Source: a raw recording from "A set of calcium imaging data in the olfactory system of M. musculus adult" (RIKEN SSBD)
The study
In vivo two-photon GCaMP imaging (Olympus FV1000) at several levels of the adult mouse olfactory system: sensory neuron cell bodies, their axon terminals in glomeruli, and mitral/tufted cell dendrites and cell bodies. The collection compares activity during nasal airflow and during odors at several dilutions.

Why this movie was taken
It is one of a series of repeated trials at airflow rates 100, 200 and 300 in the same field; here rate 100 (probably mL/min), field anterior1, trial 3. Mitral/tufted cell dendrites in olfactory bulb glomeruli are filmed in a living mouse; the GCaMP variant is not recorded. Both panels show the same 509 x 509 µm field (1.99 µm per pixel). Left: fluorescence in gray, lightly smoothed. Right: dF/F against the mean of 0-9 s, 4 µm blur: black no change, red +30%, yellow +80%, white +150% or more, blue -25%, cyan -50%. There are 104 frames, 0.429 s apart, 0.0-44.2 s of a 45 s recording, as a 3-frame running mean. Airflow times are not recorded; onset near 13 s is only inferred, and the end is unknown. No motion, bleaching or detector-offset correction; single sniffs are not resolved, and fast flicker may be aliasing.

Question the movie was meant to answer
Does the dendritic calcium signal in glomeruli change during nasal airflow at this rate, and if so where, when and in which direction?

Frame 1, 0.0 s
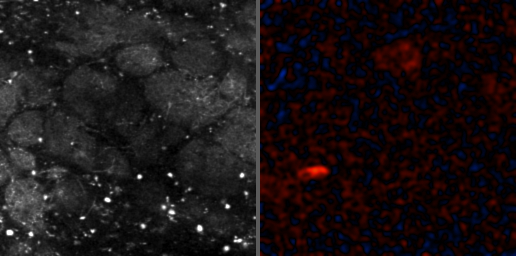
Mitral and tufted cells each send an apical dendrite into a glomerulus, where its tuft receives glutamate from the axons of sensory neurons that all express the same odorant receptor. Here GCaMP in these dendrites outlines the glomeruli as rounded, dim patches of neuropil, some with fine branches inside, separated by darker borders where periglomerular cell bodies would lie. The compact bright spots, densest at the lower edge of the field, may be overfilled processes or autofluorescent deposits; their identity can't be settled from this frame.

Calcium in a tuft rises with synaptic drive and dendritic spiking, while periglomerular and short-axon cells can restrain it. In other work, olfactory sensory neurons respond to air pressure as well as odor, and this is thought to be the main source of breathing-locked activity in the bulb [PMC8007577]. Air alone may therefore drive some glomeruli; the trial tests whether flow at rate 100 raises or lowers dendritic calcium.

The network is now in its pre-stimulus state, quiet but not silent. One small, flattened glomerulus sits clearly above its own 0-9 s mean, by roughly 25% overall and up to 40% in its core, and an oval glomerulus in the upper middle is raised by less than 10%, while the rest of the field shows mostly noise. This is probably spontaneous or breathing-driven activity, since airflow is thought to start only near 13 s.

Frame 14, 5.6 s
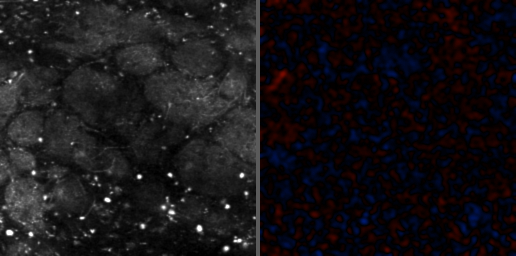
Individual glomeruli are rising and falling on their own schedules, before the inferred airflow onset. The flattened glomerulus lost its elevated calcium within about 1 s, and the oval one has slipped from above to barely below its mean. A small neighbouring glomerulus near the left edge rose over 0.9-1.7 s to roughly 15-20%, then fell about 10% below its mean from 3.4 to 5.1 s, and has nearly recovered. Roughly a third of that dip is relative, because its own transient raised the 0-9 s mean; waning drive or local inhibition could account for the rest.

Each change fills one glomerulus and stops near its border, which favours shared input to the sister tufts there over tissue movement. In other work, gap junctions and glutamate spillover also synchronise sister mitral cells. In repeat trials of this field these early swings come at different times, as expected for spontaneous activity or free breathing.

A thin oblique process near the left edge brightened weakly from 3.9 s; dendritic calcium or a slight focus shift could explain it. Any airflow response must outlast or exceed these swings.

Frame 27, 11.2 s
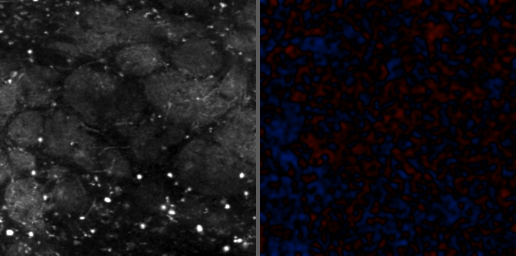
The glomerular network stays in its fluctuating baseline state; no tuft has entered a sustained response, as expected if airflow has not yet begun. The small glomerulus near the left edge dipped again over 7.7-8.6 s, by about a tenth, and was largely back within 1 s. A repeated, brief fall suits waning breath-related drive, perhaps with periglomerular inhibition, neither of which is measured here. By 11.2 s it and the round glomerulus just above are both weakly below their means, by about 3-5%. Such a shared, shallow dip could be less synaptic drive or a slight focus shift.

A patch of neuropil in the upper right rose by about 7% at 9.9-10.7 s and has already halved by 11.2 s, so it is one more brief baseline swing that precedes the inferred onset.

The oblique process switched from above its mean at 5.6 s to below it at 7.3-8.6 s, together with a thin connected branch, then recovered. Calcium could do this, but thin processes also dim when they leave the focal plane, so it is poor evidence of activity.

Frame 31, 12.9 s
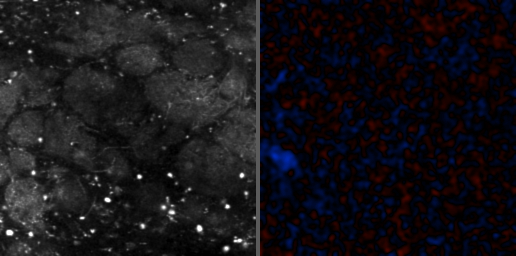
The small glomerulus near the left edge has entered a third, slightly deeper dip in its resting dendritic calcium. It falls to about 10-13% below its mean by 11.6-12.0 s and holds there through 12.9 s, about as long as its first dip at 3.4-5.1 s. Its tufts are probably receiving less spontaneous or breath-related glutamate, perhaps with periglomerular inhibition. The drop can exist only because these dendrites were partly active at rest; their early transient, which raised the reference mean, accounts for only a few points of it. It began over a second before the inferred airflow onset and resembles the earlier swings, so it should not be called a response.

The round glomerulus above has returned close to its mean while the small one sank, so their shared dip at 11.2 s did not persist. However, the oblique process has dimmed again since 11.6 s, so a local focus shift remains possible. The upper-right neuropil stays only weakly raised, and no glomerulus shows a clear activation.

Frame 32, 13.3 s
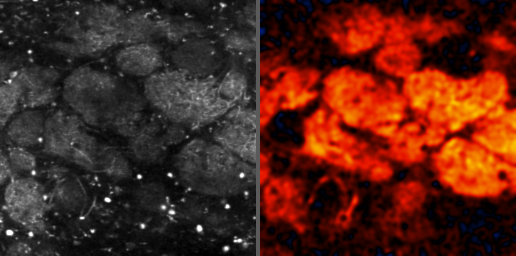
Dendritic calcium has surged in most glomeruli almost together, the first change to clearly exceed the baseline swings. Tufts near their means at 12.9 s are now about 30-50% above them, strongest in the large glomeruli on the right, whose fine branches stand out. Such synchrony suggests that airflow reached the epithelium and many sensory axons released glutamate, with dendritic spiking probably amplifying it. In repeat trials of this field the surge starts within one frame of the same time, so it is tied to the trial schedule and a chance deep breath is unlikely; mechanical drive and trace odour in the air both remain possible. The three-frame mean blurs the true speed and onset.

The response is selective: an oval glomerulus at upper right and the round one near the left edge stay near baseline beside strongly active neighbours, which argues against a general focus shift. The small glomerulus below the round one has lost its dip without clear activation. Curved processes around a mostly quiet glomerulus at lower left brighten, possibly passing dendrites. Most compact bright spots barely change, favouring deposits, but one oval, cell-body-sized spot near the left edge has gained nearly 30%, so it is probably a juxtaglomerular or superficial tufted cell.

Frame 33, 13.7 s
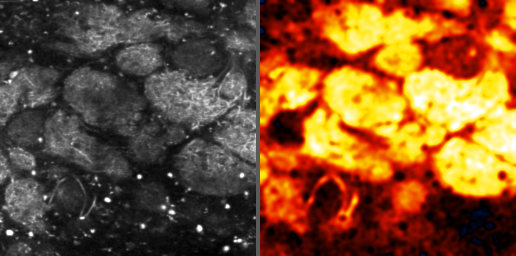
The dendritic response is still climbing. Most glomeruli have at least doubled their rise within one frame, to about 80-120% above baseline, and the large right-hand ones reach about 150% in places. The glomeruli that led at 13.3 s are still strongest, so the same inputs are mostly driving their tufts harder. Continued glutamate release and dendritic spiking probably sustain this, although the three-frame mean would also turn one abrupt jump into such a ramp.

Weaker responders are now clearer: the small glomerulus near the left edge, which had dipped before the surge, a small round one at lower middle and a densely labelled one at lower left all rise by roughly 45-50%. The round glomerulus near the left edge gains only about 5%, no more than the haze over inactive tissue, probably because its receptor type is little driven by the flow or because local inhibition holds it down. The upper-right oval gains about 20%, similar to the borders, so out-of-focus light from active neighbours could explain it. The curved processes brighten around a still-quiet glomerular core, supporting passing dendrites.

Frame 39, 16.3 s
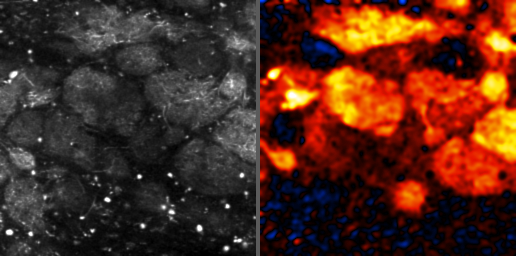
The surge peaked at 14.2-14.6 s and is now subsiding, with each glomerulus recovering at its own rate. The large right-hand tufts passed 150% in places but several are down to roughly 35%, and the oval in the upper middle and the elongated glomerulus left of centre are down to about 20%. The top glomerulus, the far-right one, a fibrous patch near the left edge and the oval cell body beside it stay at 75-125%. The small left-edge glomerulus peaked late, above 100% at 14.6-15.0 s, and it and the lower-middle one fade slowly. One indicator decay would not easily give such different rates, so sensory input, adaptation and periglomerular inhibition probably differ between glomeruli. Whether air is still flowing is unknown.

The curved processes lost most of their signal by about 15.4 s, ahead of most tufts. The upper-right oval and an upper-left patch rose briefly too, to about 40% and 30%, and the round left-edge glomerulus to about 10-15%. These rises are no larger than at many borders and could be scattered light. The oval and the round glomerulus are now back at their means, but the upper-left patch has fallen about 8% below its own. Lateral inhibition could do this, but in other work dips in mitral/tufted calcium nearly always came with less glutamate input [PMC8059884], which favours lost resting drive.

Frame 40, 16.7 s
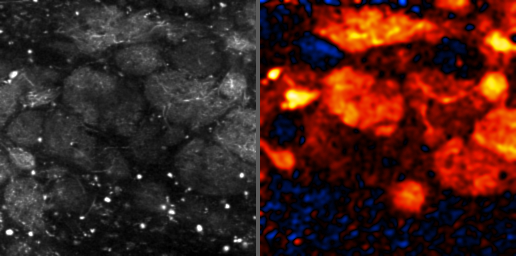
Dendritic calcium keeps falling, and the large glomerulus right of centre now shows that its parts recover at different rates. Its fine neuropil has dropped from roughly 35% to about 20% above baseline, while a curved branch along its middle and a thin process running down to a small neighbouring patch stay at about 30-50%. Thicker dendrites have less membrane per volume and may clear calcium more slowly, or these branches may belong to cells that are still driven. They may also simply have larger signals because less inactive background dilutes them.

The top and left-of-centre glomeruli lose almost a third of their rise and the right-edge one about 40%, but the small round far-right glomerulus, the upper-right patch and the left fibrous patch lose only about 15%, staying near 75-95%. Input or dendritic firing probably persists there. The upper-left patch deepens its dip to about 11% beside the still-active top glomerulus, while the upper-right oval is only at its mean, so clear suppression is confined to one site.

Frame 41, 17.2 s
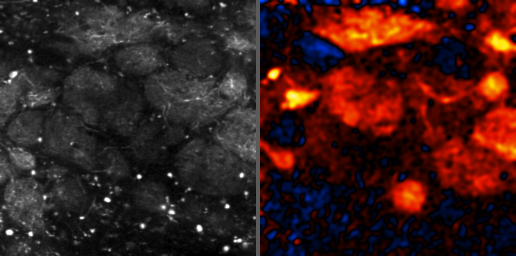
The response is separating into fast- and slow-recovering glomeruli. The large glomerulus left of centre falls from roughly 35-40% to 20-25% above baseline, and the large lower-right one drops to under 20%. In contrast, the top glomerulus declines only slightly, and the upper-right patch and left fibrous patch lose about 15% of their rise, staying near 75-80%. The small round far-right glomerulus is intermediate, falling from nearly 80% to about 60%. Each glomerulus pools input from one receptor type, so the persistent ones probably still receive sensory drive or have weaker inhibition; slower calcium clearance remains possible.

In the glomerulus right of centre, most neuropil is now at about 15%. The thin descending process fades with its small patch, but the curved branch holds at about 30-40%. Slow clearance from thicker dendrites could explain this, but the branch also runs toward the still-active far-right glomerulus, so it may be a passing dendrite of a cell with its tuft there. The connection is not resolved.

The upper-left patch remains about 11% below its mean; the upper-right oval is within a few percent of its own.

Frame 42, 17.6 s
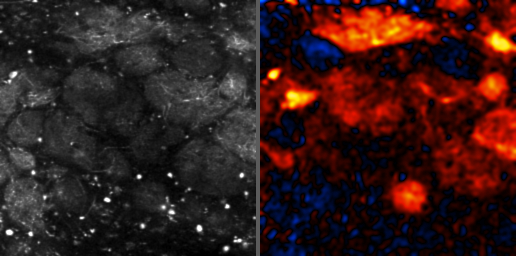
The fast-recovering glomeruli are approaching resting calcium, while a few still hold their response. The glomerulus left of centre falls to about 15% above baseline, patchily, and the large lower-right one drops to about 13%. The small left-edge glomerulus also loses over a third of its remaining rise. Sensory drive to these tufts has probably weakened, letting calcium extrusion and slow indicator decay bring the signal down.

The top glomerulus and upper-right patch barely change, so their input or dendritic firing probably continues. The small round far-right glomerulus keeps falling, from roughly 60% to 50%, so it does not belong with the most persistent group. The curved branch, in contrast, holds at about 35% over the same frame. The two therefore do not move together at this moment, which gives no support to a shared cell, although branch and tuft of one cell could also clear calcium at different rates.

The upper-left patch stays about 11% below its mean, without rebound, and the upper-right oval only about 2-3% below.

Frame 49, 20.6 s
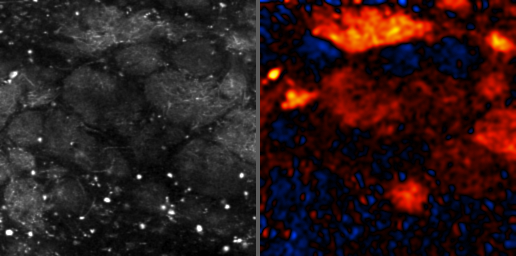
The remaining dendritic activity is now fluctuating within individual glomeruli rather than simply decaying. The glomerulus left of centre climbs back from about 13% to 20% above baseline by 19.3 s before easing, and the right-edge one from 25% to 33%. The top glomerulus swings in the opposite phase, dipping to about 36% at 19.7 s and returning to nearly 50%. A renewed rise requires fresh glutamate release or dendritic firing.

The small far-right glomerulus also recovers, to about 60% by 18.9-19.3 s, then falls to roughly 20% by 20.6 s. Its swing has much the same timing in repeat trials at this rate, which points to drive linked to the trial schedule rather than unpaced breathing. Paced airflow or reproducible circuit dynamics could do this, and sparse sampling may alias a faster rhythm. The curved branch eases from about 40% at 18.4 s and halves over the final second, as the far-right tuft falls; shared timing is compatible with one cell but does not prove it.

The upper-middle oval, an early responder, sinks about 5% below its mean from 18.9 s, and the upper-right oval sits about 4% below. Inhibition or lost resting drive is plausible, but the upper-middle oval's activity at the start slightly raised its reference.

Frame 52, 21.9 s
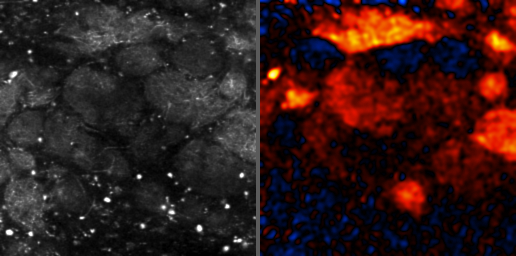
Several glomeruli are being driven again, so the late response keeps waxing and waning rather than ending. The small far-right glomerulus regains dendritic calcium from 21.0 s, rising from roughly 20% to nearly 40% above baseline by 21.9 s, while the right-edge glomerulus climbs from about 20% to 34% and the one left of centre from 12% to 18%. A renewed rise requires fresh calcium entry, probably from glutamate release or dendritic firing. A shared rhythmic input could explain the near-simultaneous timing, although sparse sampling may alias a fast rhythm into such slow swings.

The curved branch returns far less than the far-right tuft, gaining only a few percent, hardly more than the neuropil around it. This weakens the case that they belong to one cell.

The top glomerulus peaks near 57% at 21.0 s and eases to about 50%, while the upper-left patch, about 7% under its mean, and the two ovals, about 4-5% under, stay low. Their adjacency to it suggests lateral inhibition, but loss of resting sensory drive would look the same. The lower-middle glomerulus dips to about 26%, then recovers to a third above baseline.

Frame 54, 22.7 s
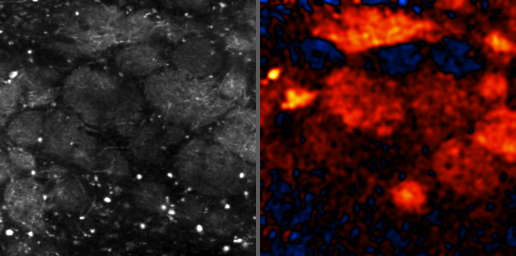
The early, fast-recovering glomeruli are being recruited again while some persistent ones weaken. Dendritic calcium in the large lower-right glomerulus climbs from about 9% to 16% above baseline, filling the tuft to its border. The one right of centre rises more faintly, to roughly 13%, and the one left of centre holds near 20% and fills in toward its lower right edge. As these rises need fresh calcium entry, sensory drive to the lower-right tufts is still available.

Meanwhile, the small far-right glomerulus drops from nearly 40% to about 30%, mostly in the last frame, and the top glomerulus eases to about 40%. These opposite directions argue against one shared drive, my suggestion at 21.9 s, unless glomeruli follow it at different phases. They also make a field-wide focus shift unlikely.

The upper-left patch and the two ovals stay slightly below their means, while the lower-middle glomerulus edges up to about 37%.

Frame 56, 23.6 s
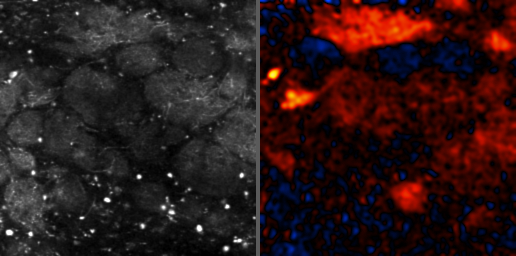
The renewed drive is collapsing in several glomeruli at once, while a few tufts stay active. Between 22.7 and 23.6 s the right-edge glomerulus falls from roughly 30% to 14% above baseline, the one left of centre from about 20% to 9%, the small far-right one from about 31% to 13%, and the lower-right one loses nearly half of its rise. Glutamate release onto these tufts has probably dropped together, letting calcium extrusion and indicator decay bring the signal down, with the far-right glomerulus leading. The fall comes about 10 s after the surge, and in repeat trials, including ones at higher flow rates, the right-edge glomerulus loses half its signal within about half a second of the same moment. A chance breathing lull would not be so punctual, so the end of a timed airflow is the likelier cause, although valve times are not recorded.

The top glomerulus and left fibrous patch lose only about a sixth of their rise, which argues against a field-wide focus shift and suggests slower decay or input that ends a little later. The lower-middle glomerulus drops from 37% to 25%, while the small left-edge one rises faintly and the round one above it begins to lift off its mean.

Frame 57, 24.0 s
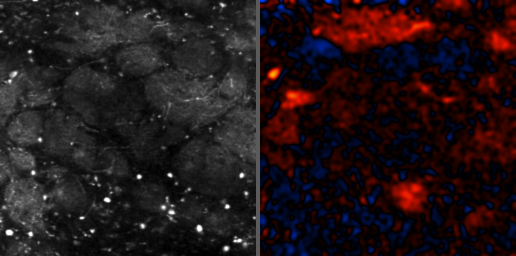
The collapse in drive has now reached the tufts that had held out. In a single frame the top glomerulus falls from roughly 35% to 18% above baseline, the left fibrous patch and the oval cell body beside it lose over a third of their rise and the upper-right patch also weakens, while the left-of-centre and right-edge glomeruli sink below 10%. These persistent tufts therefore seem to share the falling input after a lag of about half a second, as they would if airflow had ended and their receptor neurons or synapses were slower to fall silent.

The lower-middle glomerulus holds near 25%, so its input or firing probably continues. The round left-edge glomerulus, hardly responsive during the surge, is now about 10% above its mean, as the small one below it fades. Relief from lateral inhibition could explain that, but so could spontaneous input.

Short segments of the curved branch reappear at about 20% without the far-right tuft, again arguing against one shared cell, although a slight focus shift could brighten such thin processes.

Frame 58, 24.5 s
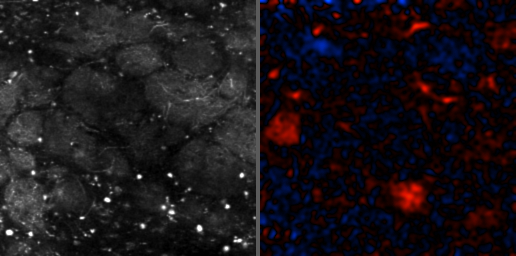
The tufts that had sustained the strong response longest have now shut down. The top glomerulus falls from roughly 18% above baseline to nearly zero within one frame, and the left fibrous patch shrinks to a remnant of about 10%. Glutamate release and dendritic firing there have probably ended abruptly, and the three-frame mean may even be stretching the fall. The left-of-centre glomerulus is back at its mean. In repeat trials the top glomerulus loses half its signal within about 0.2 s of the same time, so airflow offset explains this better than a breathing pause.

The round left-edge glomerulus instead climbs further, from about 10% to 15%, filling its tuft to the border, while the lower-middle one holds above 20%. These opposite directions argue against a focus shift. The round glomerulus begins to rise close to this collapse in the repeat trials too, which suggests an off-response or release from inhibition rather than chance input. The upper-left patch stays about 10% below its mean although the top glomerulus is silent, so lost resting drive or slow-fading inhibition may apply there.

The curved branch keeps its short active segments without the far-right tuft.

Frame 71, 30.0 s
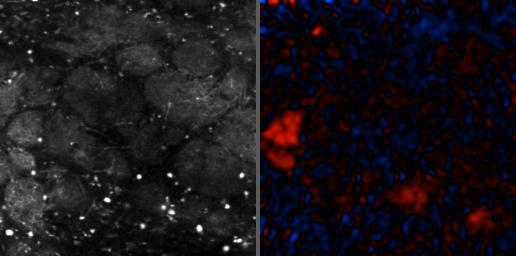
The glomerular network has settled near rest, but a few tufts have entered a separate late phase of activity. The round left-edge glomerulus, hardly active during the surge, climbs from roughly 15% to 25% above baseline by 27.5-28.7 s and stays near 20%. The same late rise follows the collapse in repeat trials and is larger in single trials at higher flow, so an off-response or release from inhibition at airflow end fits better than spontaneous glutamate.

The small glomerulus below it instead dips about 10% by 26.2 s, then swings to nearly 20% above its mean by 27.5 s. This delayed reversal, opposite to its neighbour at first, weakens simple shared disinhibition and resembles its baseline swings.

A small tapered cell or process at upper left, also active in the surge, doubles its rise from about 25% to 50% at 26.6-29.2 s, so some single cells share this late phase. The lower-middle tuft fades slowly to about 12%, a small lower-right patch waxes and wanes near 10-15%, and the far-right glomerulus dips about 10% near 28.3 s. The upper-left patch recovers by 27.5 s, about 3 s after the top glomerulus fell silent, which fits slowly fading inhibition or returning resting drive. The curved branch is quiet by then too.

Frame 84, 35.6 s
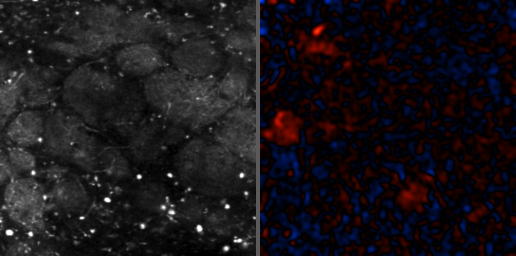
The glomeruli are back to independent, local fluctuations, much like their pre-surge state, and no field-wide activation recurs. The small left-edge glomerulus swings fastest: from about 20% above its mean at 30.9 s to roughly 5% at 31.8 s, back to 25% by 33.0-33.5 s, then about 10% below by 34.7 s, and near its mean at 35.6 s. So the raised state I noted at 30.0 s did not last. Intermittent glutamate release, perhaps breath-linked, with periglomerular inhibition probably drives these swings, though sparse sampling may alias faster ones.

The round glomerulus above eases to about 10% and stays active as its neighbour dips, which argues against a shared input or focus shift. Its persistence suggests continuing drive or lasting relief from inhibition.

The lower-middle tuft weakens to about 4% by 33.0 s and partly recovers, while the lower-right patch nearly fades and begins to return. A patch of neuropil at upper left rises weakly, by about 10-15%, from 33.0 s, and the small tapered cell beside it brightens again to about 40% at 34.7 s, probably spontaneously. The oblique process dims by about 8% until 33.5 s and then recovers, which focus could explain.

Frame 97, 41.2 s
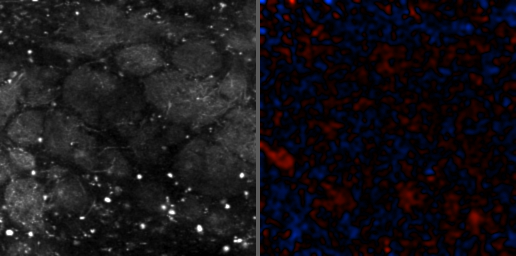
The late dendritic activity has passed from one left-edge glomerulus to its neighbour, with no field-wide activation. The round glomerulus weakens from about 11% above its mean to 8% by 37.3 s and is near its mean by 38.6 s, ending roughly 15 s of raised calcium. The relief from inhibition I suggested at 35.6 s, if real, did not last. Over the same seconds the small glomerulus below climbs from its mean to about 20% at 38.6 s, then eases to roughly 10%, together with a strip of neuropil leading from it to the left edge.

Periglomerular or short-axon cells could make the two alternate, but both were raised near 30 s, so separately fluctuating sensory input is at least as likely.

The upper-left patch fades to a few percent by 38.6 s, while the lower-middle tuft stays weakly active near 5% and the lower-right patch waxes and wanes. The oblique process dims by nearly 10% at 37.3-39.5 s with nearby neuropil, then recovers, so a slight focus shift remains possible there.

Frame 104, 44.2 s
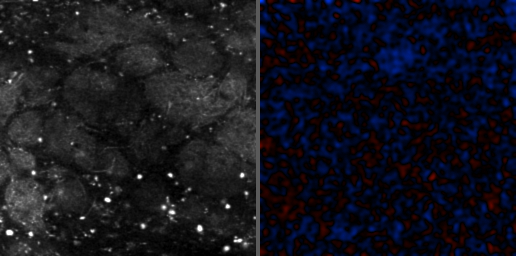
The late activity is now dying out, and the recording ends with the glomeruli at or slightly below their resting means. The small left-edge glomerulus loses its remaining 10% rise and is near its mean by 42.9 s. The lower-right patch fades by about 42.1 s, and the lower-middle tuft, the longest-active one, is nearly gone by 43.8 s. Glutamate release onto these tufts has probably lapsed.

The upper-middle oval instead swings from barely raised at 41.2-41.6 s to about 8% below its mean by 43.8-44.2 s, without strongly active neighbours. This dip is deeper than the one it showed beside the active top glomerulus, so lateral inhibition is not needed to explain either; lost resting drive, against a reference raised by its early activity, would suffice. The surrounding upper neuropil dips too, by about 3-4%, too quickly for bleaching alone, but a slight focus shift is possible.

Overall, the surge near 13 s raised dendritic calcium in most glomeruli, with activity that lingered until a collapse near 24 s, and slightly lowered it in a few. Because repeat trials show the same start and end, this activity is tied to the trial schedule and so, most probably, to airflow, although the valve times themselves are not recorded.

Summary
Sensory axons sharing one odorant receptor converge on a glomerulus and release glutamate onto mitral and tufted cell dendrites, while local interneurons can restrain these tufts. GCaMP here reports the resulting dendritic calcium, from synaptic drive and probably spiking.

From 0 to 12.9 s, single glomeruli fluctuated independently, mostly within 20%. At 13.3 s most rose almost together, reaching roughly 80-120% above baseline by 13.7 s and peaking around 14.2-14.6 s, many beyond 120%. The upper-right oval (about 40%) and upper-left patch (about 30%) rose no more than many borders, possibly scattered light, and the round left-edge glomerulus hardly responded. Recovery then diverged: many tufts were down to 5-15% by 17.6 s, while the top glomerulus, several patches and an oval cell body persisted. Between 18 and 23 s some tufts were driven again in slow swings. The upper-left patch fell about 10% below its mean and both upper ovals about 5%. Most remaining activity collapsed between 23 and 24.5 s. Local activity continued in the lower-middle tuft and left-edge glomeruli, then faded by 44.2 s.

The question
Dendritic calcium clearly changes: it rises in most glomeruli, strongest in the large right-hand ones and the top one, from 13.3 s (the 13.7 s frame shows the pattern), with uneven activity until about 24.5 s (20.6 and 24.0 s). A few glomeruli fall slightly, by 5-10% (20.6 and 24.0 s). The selectivity and return to baseline argue against a field-wide focus shift. This movie alone has no flow or breathing record, but three repeat trials at this rate and single trials at 200 and 300 start within about one frame and collapse within about half a second of the same times. The response is therefore tied to the trial schedule, most probably to about 10 s of airflow, and not to a chance breath. Mechanical drive cannot be separated from trace odour in the air. The single higher-rate trials hold a stronger late plateau, which suggests rate dependence but needs replication. The decreases more likely reflect lost glutamate drive than lateral inhibition, judging from other work [PMC8059884], but neither is measured here.

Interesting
1. The round left-edge glomerulus, nearly silent during the surge, was active from about 23 to 38 s. The rise follows the collapse in repeat trials and is larger after higher flow, so an off-response or release from inhibition is likelier than spontaneous input. Confidence is high in the link to the collapse, low in the mechanism. Test: vary flow duration, image its sensory terminals and locally block GABA receptors.

2. Glomeruli with different recovery rates lost activity almost together at 23-24.5 s, the right-edge one about half a second before the top one, and at nearly the same times in other trials. Airflow offset is the likely synchroniser. Confidence is high that it is trial-locked, moderate that it is offset. Test: record valve and respiration with faster imaging, varying flow duration.

3. Curved processes around a mostly quiet lower-left glomerulus lit up with the surge to about 80% and had lost most of their signal by 15.4 s, before most tufts. They may be passing dendrites of cells with tufts elsewhere. Confidence in that identity is low to moderate. Test: trace sparsely labelled cells through a z-stack and compare their dendritic and tuft signals.

